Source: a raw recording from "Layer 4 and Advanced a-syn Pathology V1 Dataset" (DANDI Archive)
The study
Alpha-synuclein preformed fibrils, which seed Lewy-like aggregates, were injected into mouse primary visual cortex (V1). Neuronal calcium was then imaged in vivo, in layer 4 at 3-6 months and, in a different mouse line, at an advanced stage (11-13 months).

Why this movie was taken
It is one of the spontaneous activity runs, from live Scnn1a-Cre:GCaMP8s mouse 1087, 3 months after injection. The file does not say whether this mouse got fibrils or was a control. Two-photon imaging of GCaMP8s, mainly in layer 4 excitatory neurons; it brightens when they fire and does not label aggregates. Left: fluorescence, fixed contrast. Right: same field, rise above each pixel's 30th percentile in this clip (dF/F, black 0%, white +67%), extra smoothing, dim pixels damped; fine speckle is noise, embossed edges are tissue motion. The clip covers 0-59.6 s in 150 frames, 0.4 s apart, each averaging 4 raw frames (10 Hz); it is raw frames 351-950 of 3000, so brief events are blurred. Frames rigidly aligned; no bleaching correction stated. Scale not recorded; orientation may be rotated or mirrored. No stimulus is listed.

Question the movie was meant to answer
What spontaneous calcium activity, if any, occurs in this field, in which places, when, and how coordinated is it?

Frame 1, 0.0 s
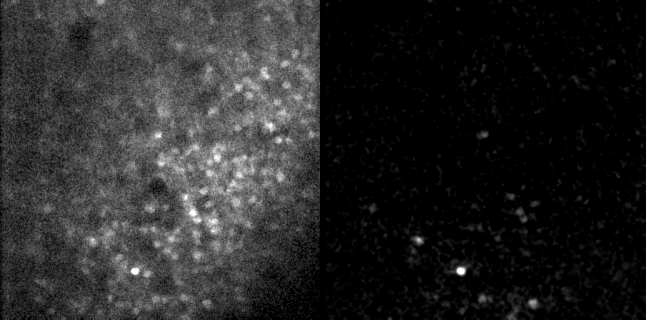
These are excitatory neurons of mouse primary visual cortex, mostly in layer 4, the main entry point for visual signals from the thalamus. Layer 4 cells also excite one another and are held in check by local inhibitory interneurons, so without a listed stimulus, any firing should reflect thalamic drive, recurrent input and the animal's arousal. Spikes open voltage-gated calcium channels, and GCaMP8s brightens as it binds the incoming calcium. The wider study asks whether fibril-seeded alpha-synuclein pathology alters this activity, but this mouse's treatment is unknown and aggregates are unlabelled.

GCaMP8s-filled cell bodies crowd a broad oblique band, probably where the imaging plane cuts through layer 4 or where expression is strongest; the dark gaps among them are probably blood vessels. The network is now in a sparse state. One neuron near the lower end of the band is far above its own baseline, consistent with a recent burst of spikes, and a few others, mostly in the same lower part, show weaker rises. The densely labelled upper part is almost silent despite its bright cells, so resting brightness here reflects indicator content or baseline calcium rather than current firing. A single frame cannot show whether the active cells fired together.

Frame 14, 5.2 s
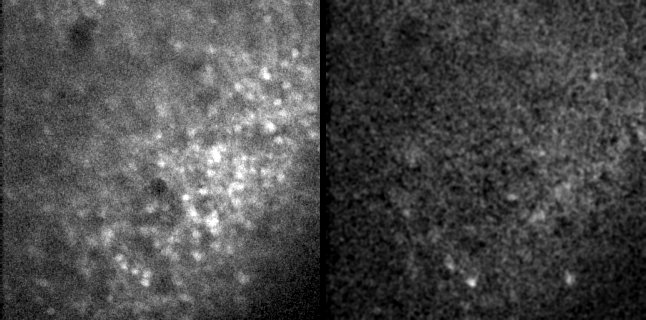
Individual neurons take turns firing, and activity moves between cells instead of spreading as a wave. The strongly active neuron low in the band stays high through about 3 s, then falls to roughly half by 4.4 s. GCaMP8s signals from brief firing usually fall within about a second, so this cell probably kept spiking before it stopped. As it fades, a separate neuron two to three cell widths away begins to rise, and by 4.8 s a third lights up beside them. A mid-band neuron flares at 2.4 s and is weak by 3.6 s, when a cell in the previously quiet upper band peaks with fainter company, then decays. These staggered transients fit sparse firing driven by each cell's own mix of thalamic and recurrent input.

At 5.2 s fluorescence rises by about 14% within 0.4 s across the field, most in the densely labelled band. The cells look only slightly softer and keep most of their contrast, so defocus alone is a poor explanation. Shared input to dendrites and axons in the neuropil is likelier, perhaps from an arousal change, but one frame does not show how many cell bodies joined.

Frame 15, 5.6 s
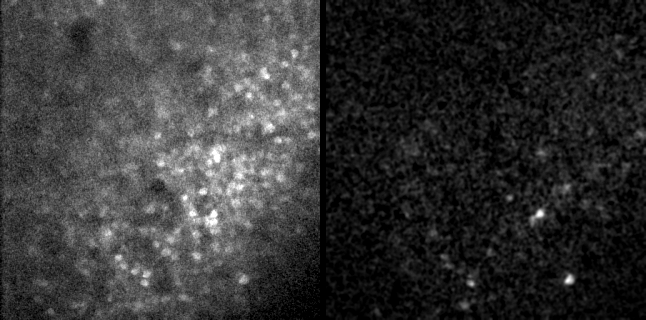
Two neurons now stand out well above their own baselines while most of the network stays quiet, so firing remains confined to a few cells. One lies in the lower middle of the band, where a dimmer close neighbour or process also lights up; the other is more isolated, beyond the lower edge of the band. Both sites were already raised at 5.2 s and are stronger and more compact now, consistent with further spikes loading calcium into the cell bodies. Sharing this interval does not show that they are coupled. The upper-band neuron fades as its calcium clears. The low neuron that began to rise after 4 s looks dimmer, but it keeps most of its excess over its surroundings, so it has probably not stopped firing.

The field-wide signal falls by about 9% within 0.4 s. GCaMP8s can fall this quickly, and the cells held most of their contrast during the rise, so a brief neuropil event is likelier than defocus; a small movement could still add to the change.

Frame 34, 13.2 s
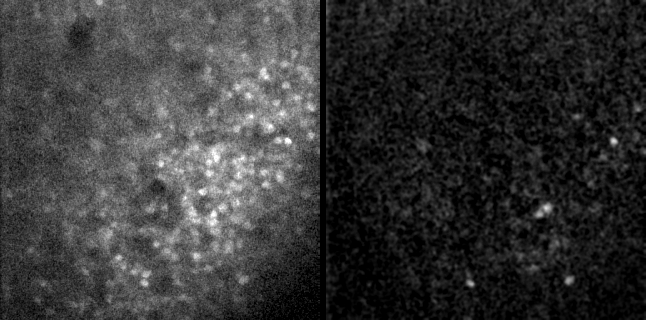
A few neurons keep firing over many seconds while others join briefly, so this sparse activity mixes persistent and transient cells. The neuron active low in the band at the start is now silent, and its neighbour, which took over after 4 s, stays elevated through 13.2 s. So does the isolated cell beyond the band's edge. GCaMP8s decays too quickly for one burst to explain this, so repeated spiking is likely, though persistently raised calcium is possible. A neuron on the band's inner edge is active at 6.8 and 8.0 s, then weak by 9.6 s. At 13.2 s a new cell flares in the upper band.

The lower-middle site contains two adjacent neurons: one dominates at 5.6 s, its neighbour at 9.6 and 12.0 s, and both are bright at 13.2 s. They could share input, although some signal spillover is possible.

Diffuse fluorescence surges repeatedly, peaking near 6.8, 8.0, 9.6 and 12.0 s with troughs of about 10% between. Cells stay sharp through most of these swings, which fits fluctuating neuropil activity better than movement.

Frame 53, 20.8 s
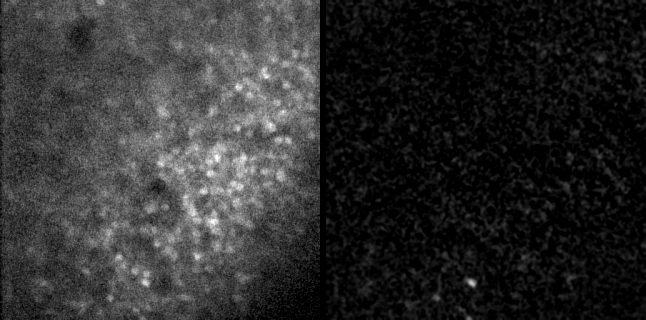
The network stays sparse, with the active set turning over until only one neuron is clearly above baseline at 20.8 s. That neuron, the persistent one low in the band, is strong from 14.4 to 16.8 s, near baseline from 18.4 to 19.6 s, then bright again. The full drop and return point to repeated bursts with calcium clearance between them, rather than persistently raised calcium. The isolated cell stays raised through 18.4 s and then fades, while the lower-middle pair weakens after 13.2 s. The upper-band cell drops by 14.4 s and rises again at 15.6 s.

Other cells join briefly: one low in the band at 15.6 s, one at the upper end of the band at 18.4 and 19.6 s, and another below the band at 19.6 s. Their staggered timing still suggests mostly independent drive. Diffuse fluorescence rises at 16.8 s, when softened cells suggest some tissue movement, and again at 19.6 s, when the cells are sharp and neuropil activity is the better reading. Cells soften again at 20.8 s, so a focus shift may exaggerate the quiet.

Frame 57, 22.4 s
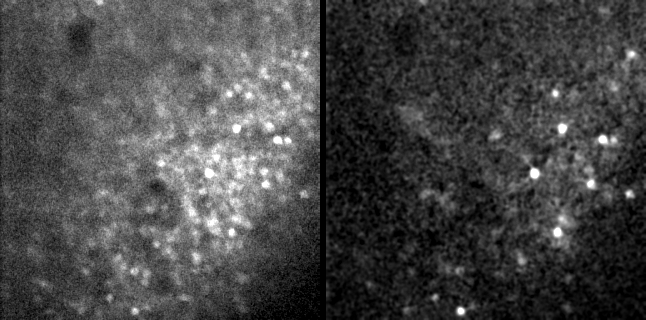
The network shifts from sparse firing to its first near-synchronous event of the clip, recruiting at least eight neurons across the middle and upper band by 22.4 s. It starts from near silence: the neuron low in the band fades by 21.2 s as another at the field's lower edge flares and stays high, with only a few weak low sites besides at 21.6 s. At 22.0 s diffuse fluorescence rises and an adjacent upper-band pair and a few lower-middle sites brighten weakly; within 0.4 s the strong cells appear, one with a fine process that is probably a dendrite.

This suggests a shared volley, perhaps thalamic or recurrent drive or a change in arousal, reaching neuropil and pushing only some cells to fire strongly. The time resolution cannot show who led. Unlabelled detail and quiet cells stay as sharp as before while fluorescence rises, so a focus shift is unlikely to have produced the event.

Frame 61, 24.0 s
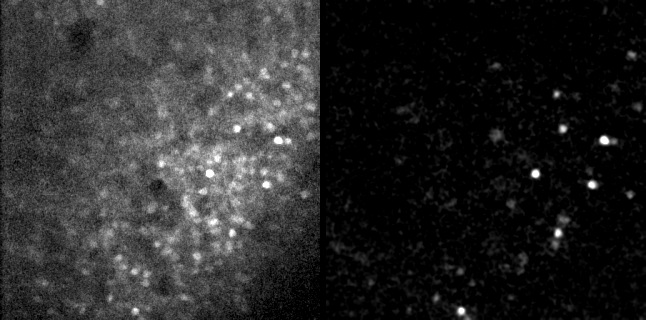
The co-active group outlasts its onset: most of the neurons recruited at 22.4 s stay bright together for more than a second, then begin to drop out unevenly. Some weaker cells, mostly in the upper band, peak around 23.2 s and fade. By 24.0 s the mid-band neuron, the brighter member of the upper-band pair, a cell on the band's outer side and a lower-middle cell remain strong. At the outer margin and the upper end of the band, other members have clearly weakened. Two further upper-band cells look dimmer, but they keep most of their excess over their surroundings. Sustained or repeated spiking in the core cells is likely, although slow calcium clearance after a strong burst could prolong the signal. Recurrent excitation or continuing shared input could maintain it.

Diffuse fluorescence eases from 23.2 s and falls by about 7% between 23.6 and 24.0 s. Cells are equally sharp before and after, so neuropil input has probably waned, which makes weak cells look more faded than they are. The core cells' persistence through this fall shows that their signal is somatic.

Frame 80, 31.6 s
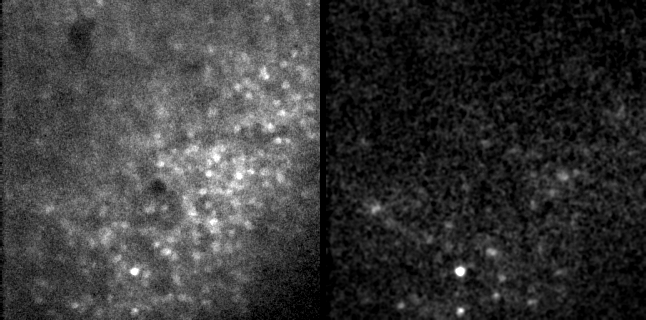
The co-active group runs down over several seconds and firing returns to a few scattered cells. The mid-band neuron, the upper-band cell and the outer-side cell are still clear at 25.2 s; the last is nearly halved by 26.4 s. The mid-band neuron is the last member clearly evident at 28.0 s, beside a faint neighbour, and it is weak by 29.2 s. This gradual, uneven loss outlasts the usual GCaMP8s decay, so core cells probably kept spiking at falling rates as shared drive or recurrent excitation waned.

Low in the band, the repeat burster fires again from about 27 to 30.4 s, and the lower-edge neuron dims but never clearly stops. By 31.6 s the burster is silent and a different low neuron fires strongly without recruiting the upper band: the cell that was active when the clip began. On the sparse inner side, a faint oblique line leads from a weakly raised spot, perhaps a neuron and its dendrite.

Diffuse fluorescence falls about 10% below its usual level at 26.4–26.8 s and rebounds by 28.0 s, probably with neuropil activity; the trough may exaggerate the cells' dimming.

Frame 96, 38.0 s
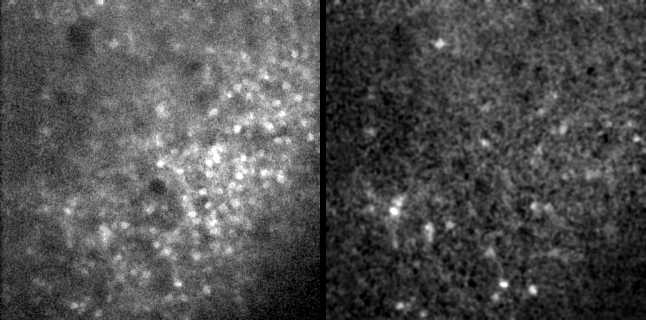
The network goes through a second, smaller co-active episode, then near silence. The low neuron strong at 31.6 s, the one active at the start of the clip, is joined by 32.8 s by two close pairs in the middle band and scattered lower cells, over raised diffuse fluorescence. Its lead does not show that it recruited them; shared thalamic, recurrent or arousal-related input is as plausible. Tissue moves here: cells blur at 32.0–32.4 s and again at 34.0 s, so the apparent onset and membership are less secure than in the first episode. On the inner lower side, one neuron dims by 33.6 s as its neighbour brightens, so the timing differs even between adjacent cells.

Only traces remain at 34.8 s and almost none at 36.0 s. This ends faster than the first episode and fits GCaMP8s decay after spiking stops, perhaps as drive is withdrawn or inhibition builds. Diffuse fluorescence also reaches its lowest level, consistent with quiet neuropil.

By 38.0 s it rebounds, and more than a dozen inner-side and low neurons brighten together, including one with a process, probably a dendrite. Cells soften briefly at 37.6 s but are sharp again at 38.0 s, so this third episode is probably real.

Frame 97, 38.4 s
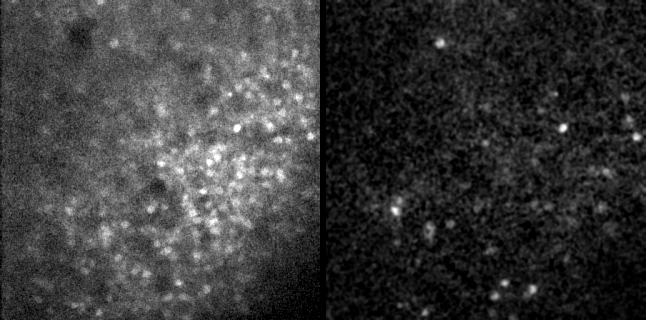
One neuron in the upper band becomes conspicuous while the scattered co-activity elsewhere continues. Its cell body, weakly raised over bright surroundings at 38.0 s, stands out as a compact source 0.4 s later, consistent with further spikes driving calcium influx. Its immediate neighbours do not follow strongly, so even in this dense patch local recurrent excitation is not visibly recruiting a cluster. A neuron at the band's outer edge also brightens. The inner-side cell, the isolated cell far above it and a few low neurons stay raised, although one low neuron weakens clearly.

Diffuse fluorescence falls by about 9% across the field as these cell bodies remain, so their signals are somatic. The co-activity is broad but weaker per cell and less concentrated in the band than the first episode. Quiet cells are as sharp before the fall as after, so ending neuropil input explains it better than a focus change. The inner-side cell's process fades too, probably because its calcium cleared.

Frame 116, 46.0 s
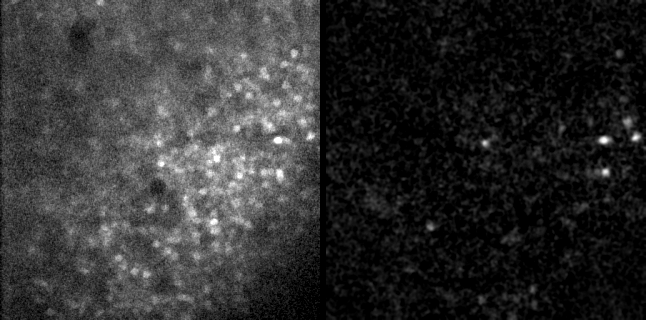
Firing moves from scattered cells to a small co-active group in the upper and outer band. The upper-band neuron from 38.4 s fades gradually and is weak by 43.6 s, too slowly for one brief burst, so it probably kept spiking at a falling rate. The isolated cell drops by 39.6 s. At 42.4 s two low neurons that were already active peak together; one is weak by 43.6 s while its neighbour lingers, so their shared timing is brief.

The field looks almost silent at 43.6 s, partly because diffuse fluorescence is low, yet a few low, inner-edge and outer-side cells are still raised. At least five neurons are strong at 44.8 s, including an adjacent upper-band pair. The outer-side and inner-edge cells were already active, so shared thalamic or recurrent input may have boosted some active cells while recruiting others. The pair belonged to the first episode, but this outer-side cell is a neighbour of that episode's outer-side member, which stays quiet, so membership is only partly shared.

Most stay bright at 46.0 s, although the upper-end cell dims. They outlast another fall in diffuse fluorescence, so their signals are somatic.

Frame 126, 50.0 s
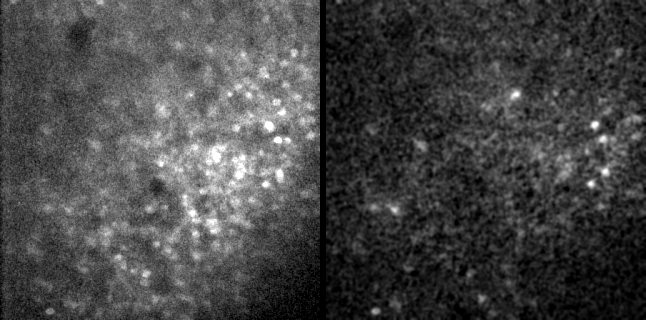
The co-active group shrinks, then the upper and outer band becomes active again with partly different members. At 46.8 s its main cells are still strong, but by 48.0 s only the inner-edge neuron, one member of the upper-band pair and the outer-side neuron stand out. Diffuse fluorescence is then about 10% below its usual level, so neuropil is probably quiet too, and the low background makes weak cells harder to see. The inner-edge neuron weakens by 48.8 s, whereas the outer-side cell stays raised throughout, probably through continued spiking.

By 49.2 s a neuron just above the upper-band pair flares, as does another on the band's inner side. The outer-side cell's close neighbour, a member of the first episode, strengthens as well. The surviving upper-band cell, weak at 49.2 s, brightens again by 50.0 s, consistent with a second burst. Shared input could be re-engaging some cells and adding others, so any recurring ensemble is flexible. Diffuse fluorescence climbs from 48.4 s while cells stay sharp, which favours shared neuropil activity over a focus shift.

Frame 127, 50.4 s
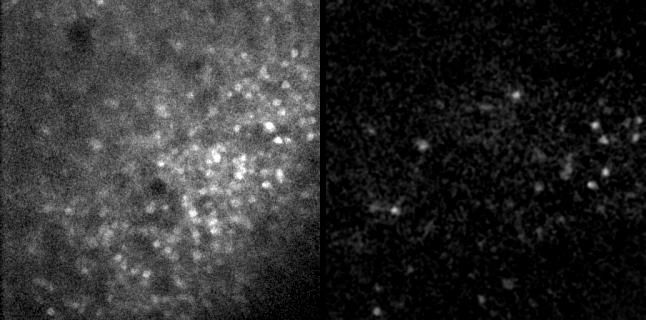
The re-engaged group keeps its members while the diffuse signal around them falls by about 10% within 0.4 s. The two upper-band neurons, the outer-side pair and the inner-side neuron all remain compact and well above baseline. They look dimmer, but the background beneath them has fallen too, and measured against it the outer-side pair is unchanged, so much of that loss reflects the missing haze rather than a matching drop in their firing. Their persistence supports real co-activity at 50.0 s, probably from continuing spikes, although 0.4 s is short enough for residual calcium to contribute.

A few other cells stand out against the drop: a neuron on the sparse inner side resolves from a smear into a compact cell body, and two spots at the band's outer margin become clearer, as does a faint mid-band cell. New spiking or the lower background could explain these. The haze fades across the whole field at once while the cells keep their contrast, which fits a shared fall in neuropil activity better than a focus or brightness change.

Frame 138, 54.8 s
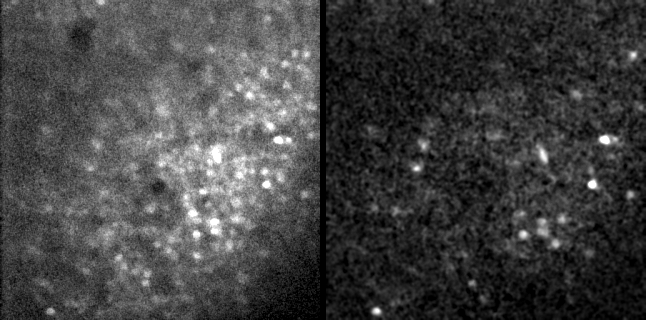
The network builds a co-active episode over about three seconds, instead of recruiting it within a fraction of a second as at 22.4 s. The previous group has largely faded by 51.2 s, with several members still weakly raised. The outer-side neuron that was strong through 44–50 s keeps declining, while its neighbour, the first-episode member, is strong by 52.0 s with a cell at the band's upper end. An elongated mid-band signal, perhaps a cell body with its dendrite or a close neighbour, joins by 52.8 s with two lower-middle cells, and both members of the upper-band pair are raised. By 54.8 s a lower-middle cluster of several neurons is active, one member of the pair is intense, and the lower-edge neuron is bright. At least six members of the first episode are active again.

The outer-side and mid-band signals persist when diffuse fluorescence drops at 53.2 s, so their activity is not just haze. Staggered joining suggests slowly growing shared drive, perhaps arousal-related, or recurrent excitation bringing cells to threshold at different times. Haze rises again from 53.6 s with little loss of cell sharpness, so neuropil probably shares the drive.

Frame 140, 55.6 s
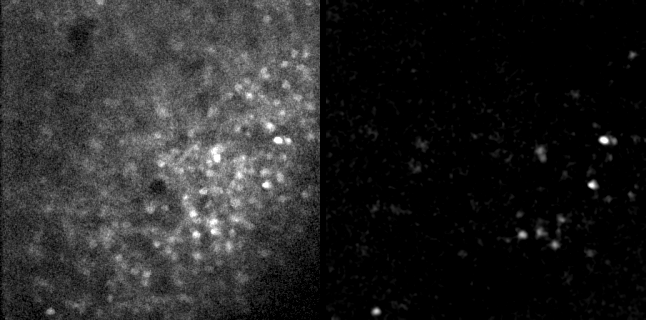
The co-active episode stops growing, and its core outlasts the diffuse signal. Fluorescence between cells eases at 55.2 s and is about 13% lower by 55.6 s than at 54.8 s, yet the intense upper-band neuron, the outer-side neuron and the lower-middle cluster remain above baseline, as does the lower-edge neuron, so haze did not create their rises. Continued spiking probably holds the strongest cells up, though residual calcium could cover so short a time. The upper-band neuron's adjacent partner, raised since 52.4 s, peaks at 55.2 s and then eases, so it is a sustained participant rather than a late recruit, although spillover from its bright neighbour may add to its signal.

Weaker participants drop out: two neurons on the sparse inner side fade to traces, and the upper-end cell dims. Their spiking may have slowed, but the field-wide fall exaggerates the loss. The mid-band signal weakens and now looks like two touching spots, favouring close neighbours over the cell-and-dendrite reading I allowed earlier.

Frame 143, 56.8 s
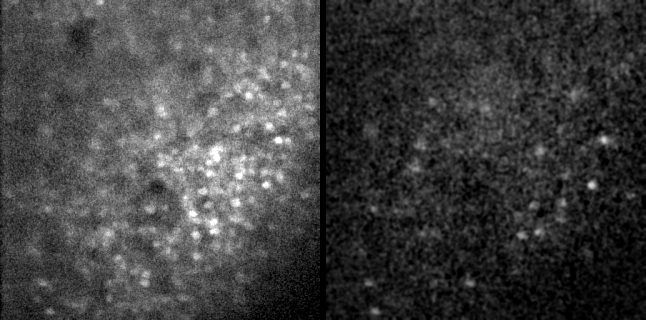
The co-active episode runs down over about a second, and the field-wide brightening that follows does not clearly restart it. From 55.6 to 56.4 s the lower-middle cluster weakens, the lower-edge neuron loses more than half its signal and the upper-band neuron's partner drops to a trace. The upper-band and outer-side neurons also weaken slightly but remain clearest, consistent with calcium clearance as spiking slows or stops in the others. The mid-band signal still resolves into two spots as it fades, supporting close neighbours. The low diffuse signal makes the whole field look quieter than these cells are.

At 56.8 s diffuse fluorescence jumps by about 16% across nearly the whole field within 0.4 s, including the sparse inner side. The upper-band neuron exceeds this background less than before, so its firing has probably waned further; the outer-side neuron keeps a clearer excess. Weak spots appear low in the field and on the inner side. Cells stay sharp through the jump, so shared neuropil input is likelier than a focus shift, but no strong somatic recruitment accompanies it yet.

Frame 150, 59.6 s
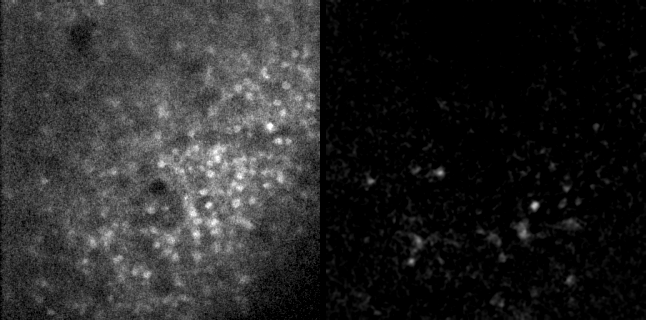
The last episode's members fade, and firing passes to a lower-middle neuron without recruiting a lasting strong group. That neuron, at most faint at 56.8 s, flares by 57.2 s and stays bright to the end, too long for one brief burst, so it probably fires repeatedly. Part of the lower-middle cluster brightens with it at 57.2 s. The upper-band pair and outer-side neuron linger until 57.6 s and are near baseline by 58.4 s, although cells blur at 57.6 and 58.4 s, so tissue movement adds to that loss. Another neuron toward the outer side is strongest at 58.8 s, and weak sites low in the band come and go.

Diffuse fluorescence stays high from 56.8 to 59.2 s and falls by about 11% at 59.6 s, yet the lower-middle neuron persists, so haze did not create its signal. Apart from the blurred frames, waning neuropil activity is the likelier cause of the fall.

Across the clip, sparse, staggered firing alternates with partial co-activity in shifting groups, most clearly from 22.4 s. Shared drive is plausible, but its source and any effect of pathology remain unknown.

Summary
Excitatory neurons, mainly of layer 4 in V1, combine thalamic input, recurrent excitation and local inhibition, and GCaMP8s brightens when their spikes admit calcium. Here, a minority fired at any moment. From 0 to about 21 s, firing was sparse and staggered. Two nearby neurons low in the band alternated: one fired at 0–4 s and again near 31–34 s, the other repeatedly from about 4 to 21 s and at 27–30 s. Around 22.4 s, at least eight neurons in the middle and upper band became active together, and the group decayed unevenly until about 29 s. A smaller lower and mid-band episode, partly blurred by tissue movement, came near 32.8 s and was almost gone by 36.0 s. A broad, weaker inner-side and low episode followed at 38.0–38.4 s, then small upper and outer-band groups at 44.8–46.0 s and 49.2–50.4 s. A slower build-up from 52.0 to 54.8 s ran down by 58.4 s, leaving a lower-middle neuron firing. Shared drive and recurrent excitation could both produce these episodes; inhibition or withdrawn drive could end them.

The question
The movie answers this largely. It clearly shows spontaneous somatic activity: isolated neurons at 0.0 and 20.8 s, and compact co-active cells at 22.4–24.0, 38.0–38.4, 44.8–46.0, 50.0–50.4 and 54.8–55.6 s. Most strong events lie in the labelled band, low in it early and often in its upper and outer parts later, with some on the sparse inner side. Coordination is intermittent and partial, with no travelling wave seen. Among about 120 active sites, coincidence exceeds that expected from independently shifted activity at 22.4–24.0 s, when up to 24 sites were active together, and more narrowly near 38.0 and 54.4–54.8 s. The episodes near 32.8 and 45 s do not exceed it, and the group near 50 s does not once haze is accounted for. The movie cannot establish who leads within 0.4 s, what drives the field-wide haze, or any effect of fibrils.

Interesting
First, at least six first-episode neurons, including the upper-band pair and the outer-side neuron, are active together again at 54–55 s, while others, such as the first episode's mid-band neuron, do not rejoin. The pair also joins at 44.8–46.0 s, with a neighbour of the outer-side neuron. They may form a flexible ensemble sharing input; in layer 2/3 of mouse visual cortex, ensembles can be stable for weeks or transient (PMC8376248). Confidence is moderate for recurrence, low for connectivity. Test by extracting cells from all 3000 frames, comparing correlations with time-shuffled data, then mapping connections with holographic stimulation.

Second, some neurons stay raised for seconds while adjacent cells stay quiet or fire at other times. This could reflect strong individual input or high excitability. Confidence is high for prolonged activity, low for cause. Spike inference at 10 Hz or faster, cell-attached recording and post hoc aggregate staining, compared with controls, would test it.

Third, diffuse fluorescence swings by up to about 13% either side of its usual level, often within 0.4 s and more when many neurons are active. Quiet cells usually stay sharp as it rises, vessels brighten less than nearby tissue, and bright quiet cells do not scale with it, so neuropil activity is likelier than a focus or brightness change. In layer 2/3 of mouse V1, neuropil fluctuations are likewise coherent over at least 200 µm (PMC5519560). Real blur occurs at 32.0–32.4, 34.0, 37.6, 57.6 and 58.4 s. Confidence is high that the signal fluctuates, moderate that it is neuropil. A calcium-independent marker with pupil and running records would test this.

